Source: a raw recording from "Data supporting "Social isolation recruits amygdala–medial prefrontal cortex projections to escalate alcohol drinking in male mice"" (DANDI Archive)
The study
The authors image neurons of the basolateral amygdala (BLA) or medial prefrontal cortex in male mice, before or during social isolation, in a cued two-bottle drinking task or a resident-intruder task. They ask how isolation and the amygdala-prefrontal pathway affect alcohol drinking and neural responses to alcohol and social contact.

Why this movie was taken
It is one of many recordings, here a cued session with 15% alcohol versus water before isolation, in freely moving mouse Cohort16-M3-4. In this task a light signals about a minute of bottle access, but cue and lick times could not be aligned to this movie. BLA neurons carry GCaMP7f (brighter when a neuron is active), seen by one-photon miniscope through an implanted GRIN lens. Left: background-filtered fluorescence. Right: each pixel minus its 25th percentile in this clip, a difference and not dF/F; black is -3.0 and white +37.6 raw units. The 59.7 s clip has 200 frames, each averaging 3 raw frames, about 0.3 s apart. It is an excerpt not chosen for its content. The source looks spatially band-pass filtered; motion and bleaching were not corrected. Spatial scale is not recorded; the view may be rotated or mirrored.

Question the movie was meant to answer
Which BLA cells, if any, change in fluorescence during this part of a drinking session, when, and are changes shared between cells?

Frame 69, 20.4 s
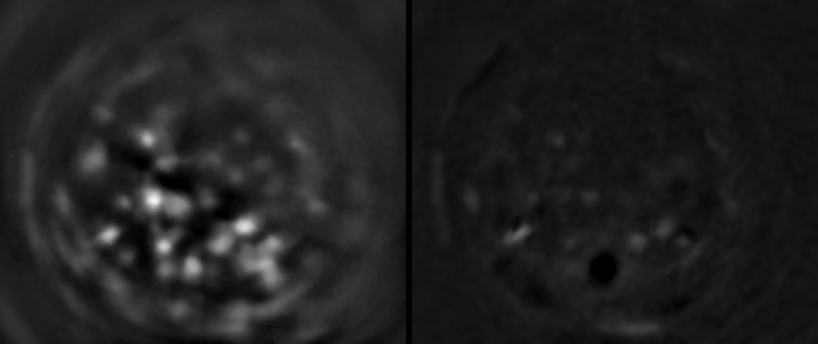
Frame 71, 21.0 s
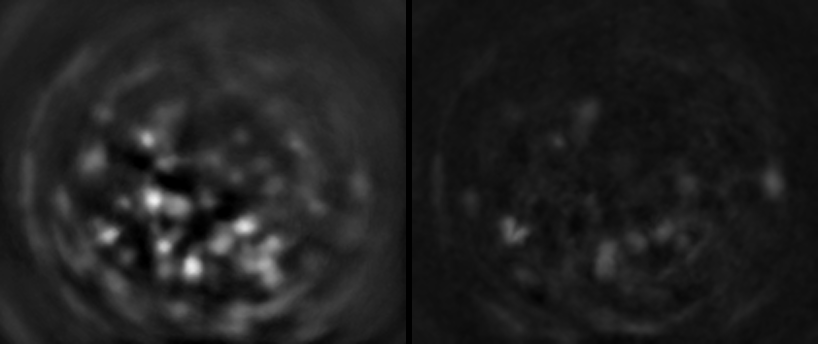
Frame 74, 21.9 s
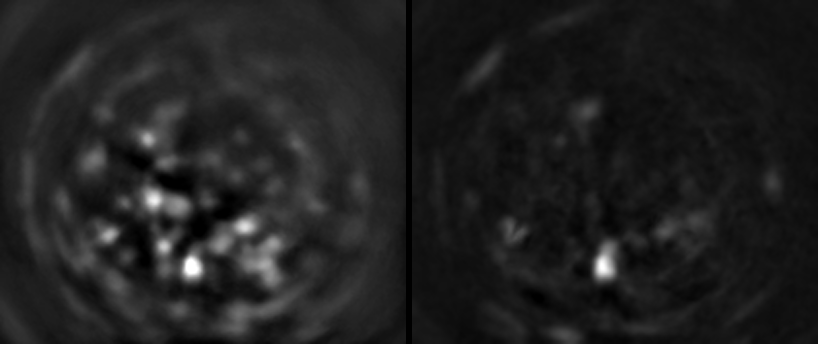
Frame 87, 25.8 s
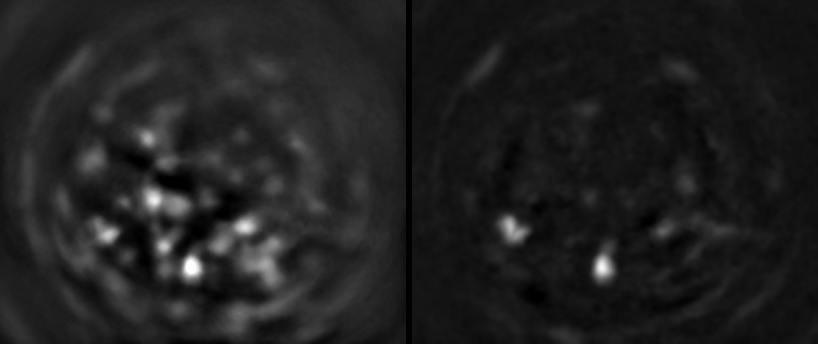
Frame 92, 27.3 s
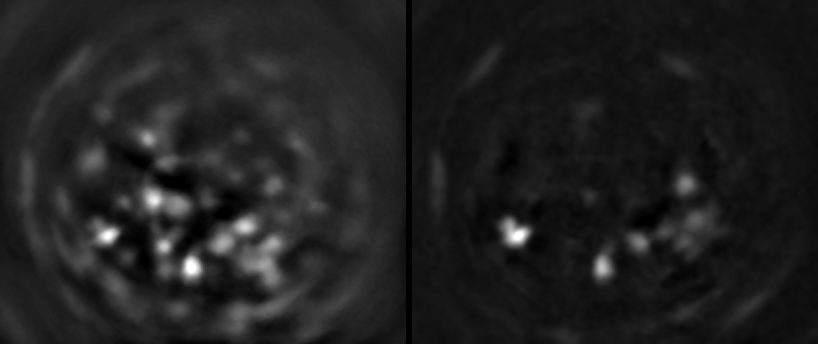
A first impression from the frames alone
Selective group onset of at least seven BLA sources within two frames, followed by different durations. Seen: at 20.7-21.0 s scattered sources on both sides of the field step up together, while several of the brightest somata do not. The sources then peak at different times, and only the lower-cluster neuron becomes very strong. Established: BLA principal cells fire sparsely under strong local inhibition. Inference: a brief common input or a release from inhibition reached a chosen subset, and each cell set its own response length. The notes report that no random time shift of the onsets matched this group, although some sources were picked because they changed then.

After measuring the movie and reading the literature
Scattered amygdala cells switch on nearly together
In one minute of one mouse's drinking session, 5 to 16 scattered spots of amygdala activity (10 of 28 at a middle setting) brightened within about half a second while the brightest steady cells did not change, more than chance timing gives, although how many separate cells these are and what triggered them is untested.

Limits first. The cause cannot be tested: cue, licks and head movement are not aligned to this clip, only one movie of this mouse exists, and the excerpt is about 1% of the session. One statistical check is also mixed. When sources are chosen without looking at the event, its size exceeds chance in 10 of 18 analysis settings.

What is seen is clear. Between 20.7 and 21.3 s separate spots on both sides of the field brighten almost together: lower cluster, left and right margins, upper patch, a compact soma, the right group, the bottom edge and, slightly slower, the upper-left streak. With sources taken from any time in the clip, 10 of 28 start within two frames at a middle setting, 5 of 18 to 16 of 48 across settings. Shifted timing rarely reaches this (p at most 0.0053 in 18 of 18; local jitter below 0.05 in 17 of 18). The two tests differ because several members fire only at this event and vanish when it is left out. For those members I cannot prove that each is its own cell.

The usual artefacts fit poorly. The image moves slightly at frame 68 but is still at 70-72. Motion, gain and focus explain 4-9% of the change, against 20-35% at known motion steps. When the strongest cell fires again, distant sites stay nearly flat. Band-pass filtering darkens surroundings and frame averaging hides order within 0.3 s; neither creates distant bright spots.

The first report needs narrowing. The V is two sources, one starting earlier with the small movement. The strongest cell is clipped in display, and others fire again later, so durations are only partly informative; less affected sources fall to half in 1.8 to 5.7 s. A second co-onset near 27 s has mostly different members.

Among four other BLA movies, one has weaker co-onsets that do not survive merging clearly, and three show none of comparable size; no group follows the cue in three of three cued BLA clips.

A common excitatory input, release from inhibition, and a shared behavioural trigger all fit. The paper reports cue, lick and non-task responses in such neurons. The nearest work I opened shows selective BLA subsets turning on abruptly and decaying slowly at known events (PMC9638002), and sparse, partly synchronous BLA calcium activity (PMC13735391). What remains is one sound example, without a known trigger, of a familiar kind of event.

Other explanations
Motion or focus (about 0.05): a step at f67-68 precedes the group by about 0.9 s and one V arm steps with it; f70-72 steps are 0.035-0.072 against median 0.072. Counting bright against dark spots alone is weak evidence: a quiet period gave 7 against 3 small spots, max 3.3 units, versus 11 against 3, max 26.5, at the event, and a lone cell gave 4 against 12. A head movement as behavioural trigger is not excluded.
Glow or side-lobes of the lower cell (about 0.03): at its second transient (+32.9) other sites changed -1.9 to +0.5, except V arm +3.7, lower-left +2.4 and the earlier V arm -2.9.
Chance overlap (about 0.08): disfavoured by a check, not by all of a check.
Fewer cells than sources (about 0.35 that there are under seven): edge arcs may be aberrated or neuropil, two sites are one.
Ordinary response to cue, lick or bottle movement (about 0.5 as trigger): untestable here; no comparable group at the cue in three other mice.
Processing: the movie is 8-bit, band-pass filtered, averaged over 3 raw frames (0.3 s), and clipped in display. Filtering makes dark surrounds, averaging hides order within 0.3 s, clipping flattens the lower cell; none makes distant bright spots. I measured the left panel, so baseline subtraction cannot cause it. The excerpt is 600 of 48,135 raw frames (1.2%), so frequency in the session is unknown.

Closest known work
Nearest: PMC9638002 (opened, passages): rat BLA units; selective subsets rise abruptly at event onset and decay slowly; 28% speed-correlated. Same: chosen subset turns on and persists. Differs: spikes, known stimuli, minutes-long.
PMC13735391 (opened, passages): GRIN-lens BLA calcium, sparse and more synchronous among near neighbours, mainly anaesthetised. Differs: here members were not closer than random (p closer 0.40-0.87).
PMC8917150 (opened, passages): cofiring BLA ensembles in rats with fast oscillations; electrophysiology, fear memory.
PMC13596657 (opened, passages): preprint, interneuron-driven rhythms recruit BLA subsets; optogenetic drive, 30 s averages.
PMC13633117 (opened): same dataset, no within-mouse co-onset test found.
PMC8917207 (search abstract only): PV bursts synchronise BLA inhibition and principal-cell firing.
Left as new: only this single un-aligned example.

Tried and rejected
Motion or focus as cause (paired-edge signature seen in rec_16131750). Glow from the strong cell. Fixed delay after motion: correlations -0.24 to 0.00 in this movie at all lags, and none above the null in five movies. Local cluster. A fixed recurring group: f71 and f92 maps r = -0.03. The 0.68 map correlation with f142 reflects the lower cell, an inference. My earlier statement that the event survives without registration is narrowed: it does with sources from the whole clip, but in only 3 of 9 leave-out settings.

